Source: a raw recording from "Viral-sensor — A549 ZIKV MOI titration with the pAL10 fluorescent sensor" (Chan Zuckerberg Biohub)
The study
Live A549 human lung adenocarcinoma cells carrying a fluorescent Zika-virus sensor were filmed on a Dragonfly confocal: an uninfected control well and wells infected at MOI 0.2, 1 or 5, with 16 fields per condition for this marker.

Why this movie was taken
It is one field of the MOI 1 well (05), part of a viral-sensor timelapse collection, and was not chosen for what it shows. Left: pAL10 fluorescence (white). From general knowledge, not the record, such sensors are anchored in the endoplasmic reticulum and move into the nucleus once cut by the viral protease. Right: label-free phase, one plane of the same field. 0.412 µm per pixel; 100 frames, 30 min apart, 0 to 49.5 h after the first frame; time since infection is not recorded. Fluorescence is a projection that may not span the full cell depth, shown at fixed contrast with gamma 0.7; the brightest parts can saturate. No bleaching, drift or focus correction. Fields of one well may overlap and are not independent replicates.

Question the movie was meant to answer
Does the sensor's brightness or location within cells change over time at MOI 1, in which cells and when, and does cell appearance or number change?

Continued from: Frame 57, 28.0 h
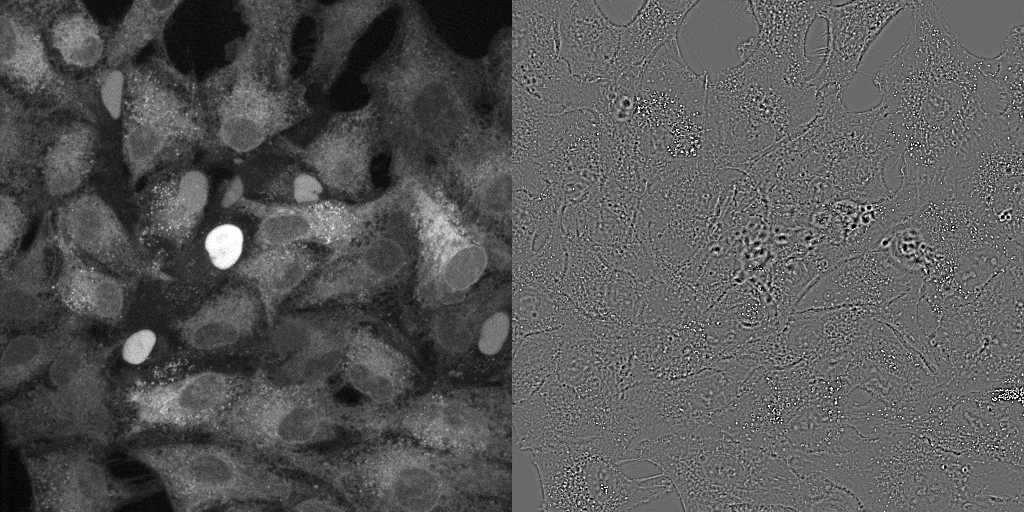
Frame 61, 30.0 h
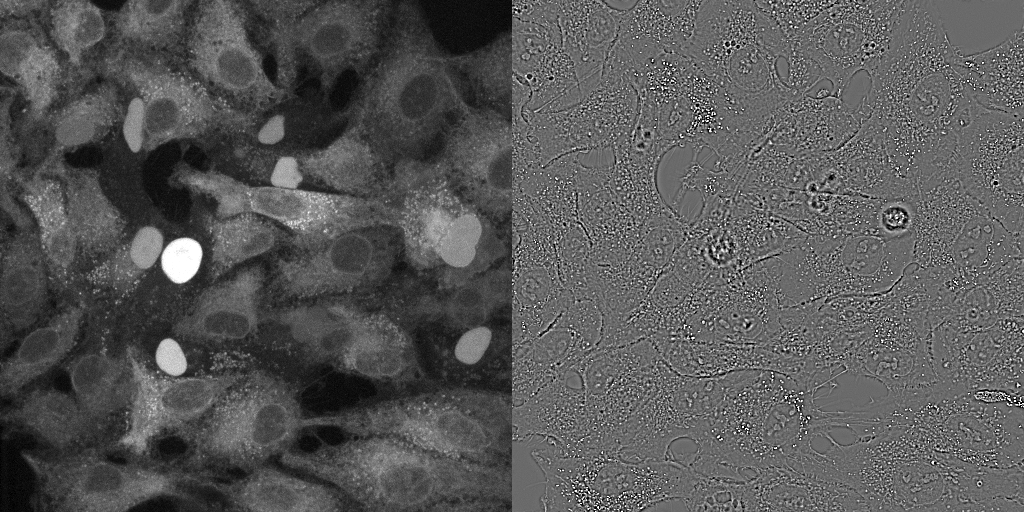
Another cell is converting in view: the large, ER-bright cell toward the right edge. Its nucleus roughly matches its ER at 28.0 h, still rimmed, then fills through 29.0 h and stands out evenly by 30.0 h as the meshwork fades. Its late timing fits second-round infection or a slow first round. In the puncta-rich cell, the diffuse ER signal keeps falling while puncta trail along the margin, again suggesting a pool spared cutting or import. The upper-left unconverted cell's nucleus now slightly exceeds its cytoplasm, a tentative start.

The faint nucleus brightens again from 28.5 h as it moves upward, so its earlier dimming was probably focus or overlap, not loss. The brightest nucleus also loses its notch.

At lower left, two rounded bodies at 29.5 h have flattened by 30.0 h, probably a completed division. The dead cell's fragments compact, one into a round, sensor-poor body; engulfment is possible but not shown. Neighbouring cells retract, opening a gap beside the converted cells, which stay attached.

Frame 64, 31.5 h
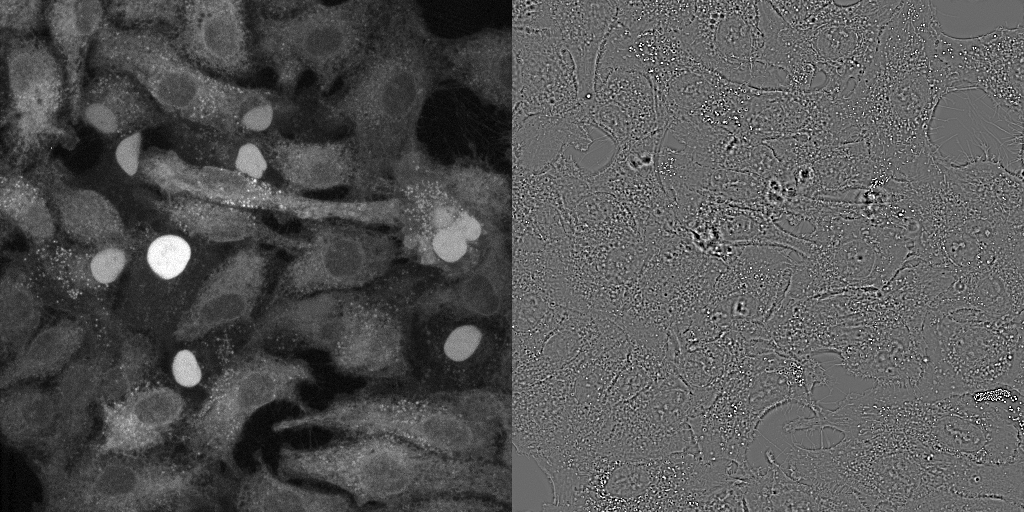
The upper-left cell's tentative start at 30.0 h is now a clear conversion: its nucleus fills evenly and stands out from its cytoplasm through 31.0–31.5 h, which suits sensor cutting and import. It lies close to older converted cells, so local spread is possible, though a slow first-round infection isn't excluded.

The ER-bright cell toward the right edge stays converted, but by 31.5 h its filled nucleus has become several smooth lobes around a bright, hazy perinuclear mass. An ER-derived compartment could be indenting it, but reversible mechanical load or a second overlapping nucleus would look similar. Coarse puncta persist there and in the puncta-rich cell.

The long ER-bright cell extends a broad leading edge into the gap beside the converted cells, largely closing it by 31.5 h. It presses close to a converted nucleus that becomes half-moon shaped, which suits compression. Its own nucleus loses contrast in the last frame, perhaps through overlap. Elsewhere, retracting cells open new gaps with fibres. The round dead-cell fragment becomes irregular as its neighbours move.

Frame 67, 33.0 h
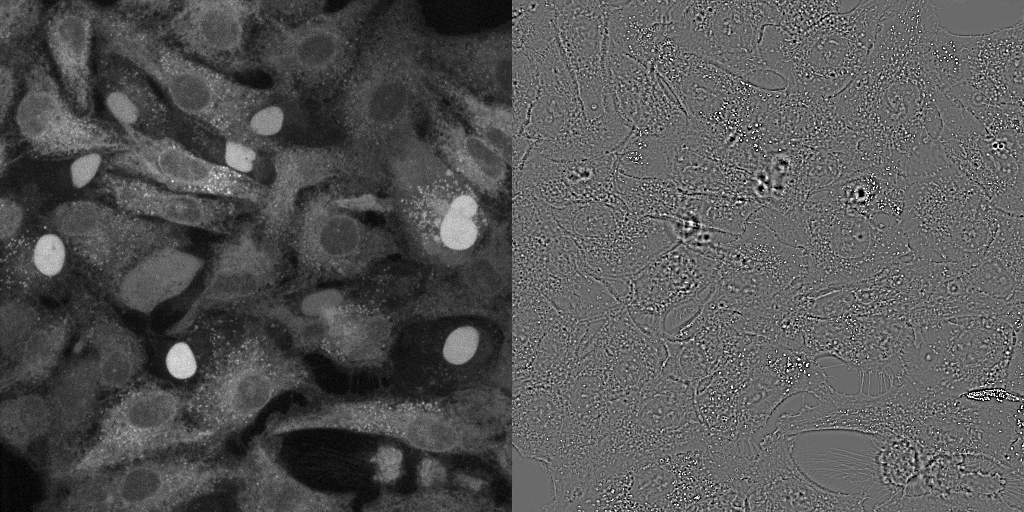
The cell with the brightest converted nucleus abruptly loses its nuclear barrier. Its sensor is compartmentalised at 32.0 h, spreads evenly through the whole cell by 32.5 h, then stays inside as the cell pulls in to a smooth oval by 33.0 h. Retention argues against immediate plasma membrane rupture. Mitotic envelope breakdown fits the rounding, but nuclear rupture in a dying infected cell is also possible, as no chromosome plate or daughters are visible.

At lower right, an unconverted cell retracts off its fibres, shows a sensor-poor centre at 32.5 h, and becomes several coarse, lumpy bodies by 33.0 h. Blebbing division and fragmentation both fit; respreading would favour division.

Beside a granular central-right cell, a nucleus fills evenly from 32.0 h, probably a new conversion. The long ER-bright cell's nucleus is again dim and rimmed, so overlap likely explains its earlier contrast loss. The half-moon nucleus rounds toward an oval, supporting reversible compression.

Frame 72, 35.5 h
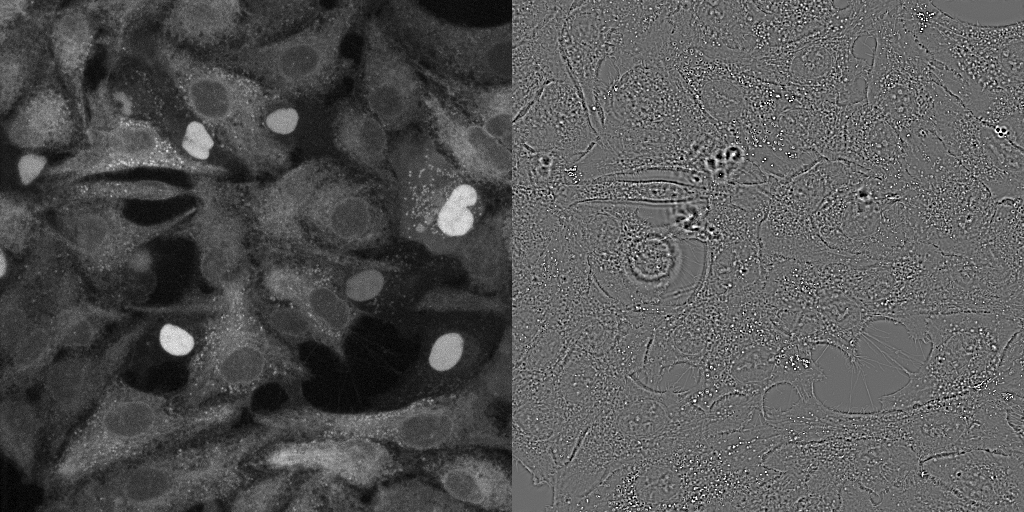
The oval cell that lost its nuclear barrier is not completing a normal division. It rounds and shrinks through 35.0 h with its sensor spread evenly, and shows neither a chromosome plate nor daughters. Its sensor nearly fades from view at 35.5 h while the round body persists in phase, but the whole field is dimmer and softer in that frame, so a shift in focus explains this at least as well as leakage. Slow death after nuclear rupture or a stalled mitosis would both fit. The retained sensor argues that the plasma membrane was still intact at 35.0 h.

Unconverted cells keep dividing. The lumpy lower-right bodies respread as sensor-bearing daughters from 33.5 h, so this was blebbing division, not fragmentation. An upper-right cell rounds with a sensor-free centre at 34.0 h, appears as two cells at 34.5 h and respreads by 35.0 h, in contrast to the oval cell's prolonged rounding.

The central-right nucleus stays evenly filled above its faint cytoplasm, confirming conversion. The faint upper-left converted nucleus appears as a small, dim crescent at 35.5 h, which the same focus shift could produce, so collapse is not shown. The left-edge converted cell is migrating out.

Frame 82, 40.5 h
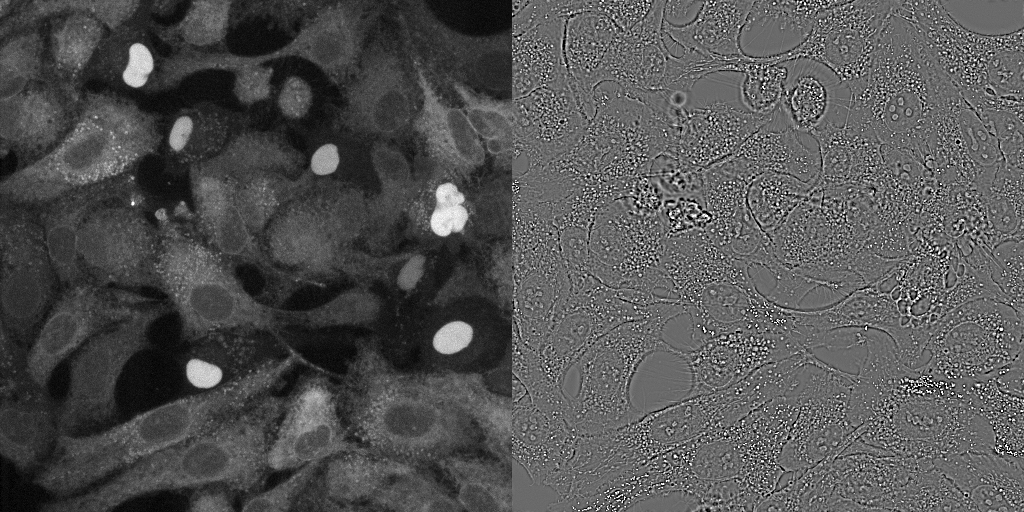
The oval cell's remains are now breaking up, following death rather than division. Its round, sensor-filled body is again plain at 36.0 h, so the membrane had still held its soluble fragment. The body then flattens, holds a condensing bright core at 36.5–37.0 h and becomes intense fragments by 38.0 h. These scatter into dimmer granules and nearly disappear by 40.5 h. Rounding for some three hours without daughters, then condensation and fragmentation, suits death out of a stalled mitosis or after nuclear rupture, although a second dying neighbour could supply some of this signal.

The central-right converted cell develops crowded, coarse vacuoles by 39.0–40.5 h while its nucleus narrows. In other work, Zika causes ER-derived vacuolation before a paraptosis-like death (PMC6971992), which would fit, but the vacuoles' origin is unseen here. The multilobed converted nucleus stays filled.

The faint upper-left crescent is a smooth oval again by 36.5 h, so that nucleus had not collapsed. Both left-edge converted nuclei leave the field, and no new cell converts convincingly. An unconverted upper cell is replaced by two rounded, refractile bodies at 40.5 h, probably daughters.

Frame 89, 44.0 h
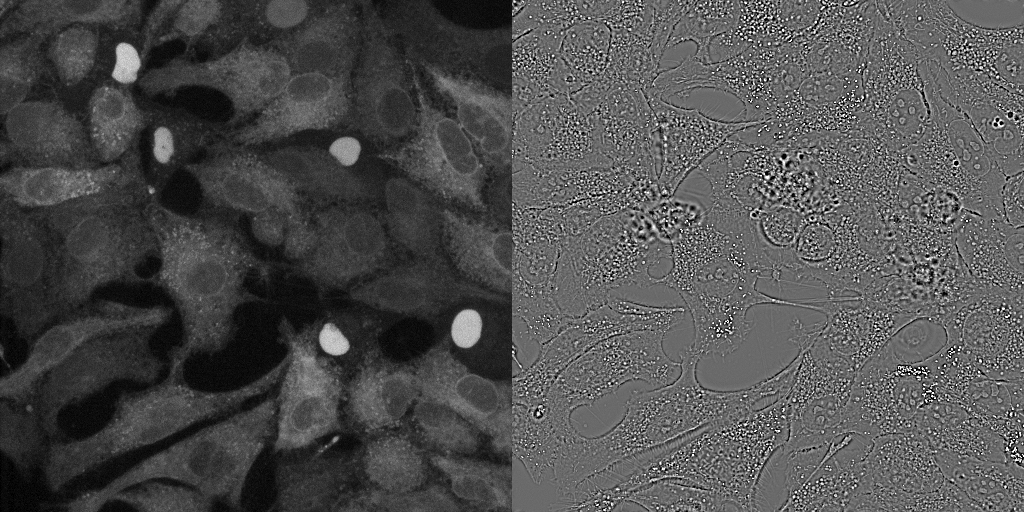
Two converted cells now die, by different routes. The multilobed cell loses its nuclear sensor between 40.5 and 41.0 h as it breaks into a rosette of blebs. These hold some sensor until about 42.0 h, and by 43.0 h a round body lies there in phase without visible sensor. Blebbing suits apoptosis-like death followed by leakage. The central-right cell's nucleus shrinks and fades over 41.0–41.5 h and is gone by 42.0 h, leaving coarse debris, so its vacuolation did precede death. Each dies roughly 9–11 h after conversion. By contrast, the cell that converted at 31 h shows its nucleus as a thin crescent over 41.0–42.5 h, then as a full oval by 43.0 h with the cell intact, so a vanishing nucleus alone does not mark death.

Near the centre, another cell becomes a blebby cluster at 42.0 h, then debris, without visible conversion. Bystander death or undetected infection could explain it.

The unconverted puncta-bearing upper-left cell rounds by 41.5 h and becomes two spread, puncta-bearing daughters by 43.0 h. The two refractile bodies also respread with rimmed nuclei, confirming division. The lower converted cell still migrates, its nucleus notching and rounding again. An evenly filled nucleus appears at the upper edge, its conversion time unknown.

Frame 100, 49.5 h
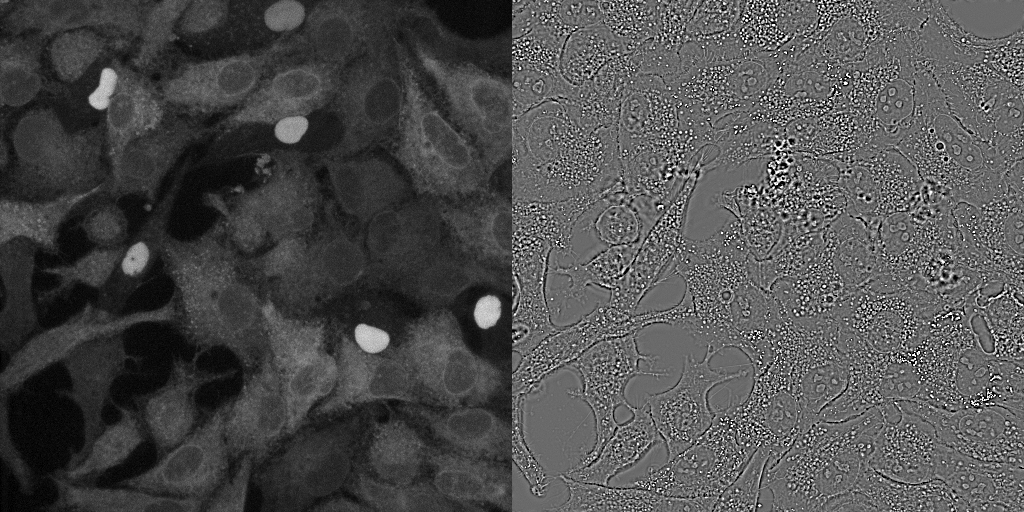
The infection signal is now holding steady rather than spreading through this field. Six cells keep sensor-filled nuclei to the end, none visibly dies and no rimmed nucleus newly fills. At least two of them, the lower compact cell and one faint upper sister, have held nuclear sensor for about 34–36 h, so conversion does not always lead to early death. The upper-edge nucleus brightens further, probably through continued cutting and import. The many cells that stay rimmed may be uninfected or resistant, or infected without enough protease activity to detect.

Conversion does not stop movement. The cell that converted at 31 h stretches into a spindle and migrates down the gap, while the upper-left nucleus, first filled on the right side near 21 h, pinches into a dumbbell, probably under mechanical load.

Unconverted cells still divide. A left-hand cell rounds by 47.5 h and becomes two bodies by 48.5 h, and another pair is rounded at lower left by then. By 49.5 h the lower pair has respread while the left-hand pair is only beginning to. Two rounded bodies beside the central debris at 44.0 h flatten by 45.0 h, probably daughters too. Division thus offsets some of the loss. The dead cells' remains shift and fragment, probably pulled by neighbours. Uninfected fields filmed alongside show neither filled nuclei nor such debris by this time, which ties both to infection but does not prove how the cells died.

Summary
A549 cells hold the pAL10 sensor in an ER-like meshwork around dim nuclei. Zika's protease is thought to cut it, freeing a fragment that enters the nucleus, as shown for a similar flavivirus sensor (PMC9640912). Nuclear signal begins to climb in one cell at about 10–11.5 h, while cells crawl, divide and form a fuller sheet. From about 12 to 17.5 h several cells convert: each nucleus fills over roughly 1–3 h while its ER signal fades. They include two faint sisters born at 12 h, and a compact pair that are probably sisters too. One cell converts near 21 h and more at about 26–32 h, perhaps through a second round of infection or slow first-round infections. Converted cells stay attached and motile for hours. One probably dies at 24 h. Another loses its nuclear barrier at 32.5 h, rounds without daughters and fragments by 38 h. Two more die at about 41–42 h, one blebbing and one after coarse vacuoles form. Another cell dies without visible conversion. Unconverted cells keep dividing. At 49.5 h six sensor-filled nuclei remain among many rimmed ones.

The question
The movie answers this largely. Sensor location clearly changes in a minority of cells: nuclei are dim at 0 h, filled in several cells by 15.5 h, and brighter by 24.5 and 31.5 h. Brightness rises in these nuclei as their cytoplasm empties, so redistribution explains much of it. Three uninfected fields show no such filling over the same 49.5 h, and a second MOI 1 field does, so the change is tied to infection. Unconverted cells dim late, but uninfected cells dim too, so bleaching, expression or focus probably contributes. Some converted cells bleb, vacuolate or become debris; uninfected fields show no lingering debris at the end. The field becomes more crowded through division and migration, but movement across its edges prevents a reliable cell count. Time since infection is not recorded.

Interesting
First, bright puncta persist while diffuse ER sensor disappears. They may be lysosomal or aggregated sensor spared cutting or import. I am confident they persist, but not what they are; unconverted and uninfected cells have them too. Lysosome and ER markers, plus a cleavage-resistant sensor, would test this.

Second, converted nuclei repeatedly indent, become lobed and round again within hours. Reversible cytoskeletal or neighbour-cell load seems likelier than a fixed replication compartment, but only with low to moderate confidence: the brightest nucleus lost about 40% of its summed signal while flattened and regained it, and some crescents fall in slightly defocused frames, so tilt out of the imaged depth contributes. Full-depth stacks with lamin, actin and double-stranded RNA would separate these.

Third, fate after conversion varies widely. Three deaths follow by roughly 9–11 h and the brightest cell lasted about 20 h, whereas the tracked survivors still hold nuclear sensor at 49.5 h after about 18, 28, 34 and 36 h. Survival may depend on viral load or host response. The times are fairly secure but the cells are few, and sisters are not independent. Automated tracking across wells, with viral RNA, caspase and membrane-permeability reporters, would test it.

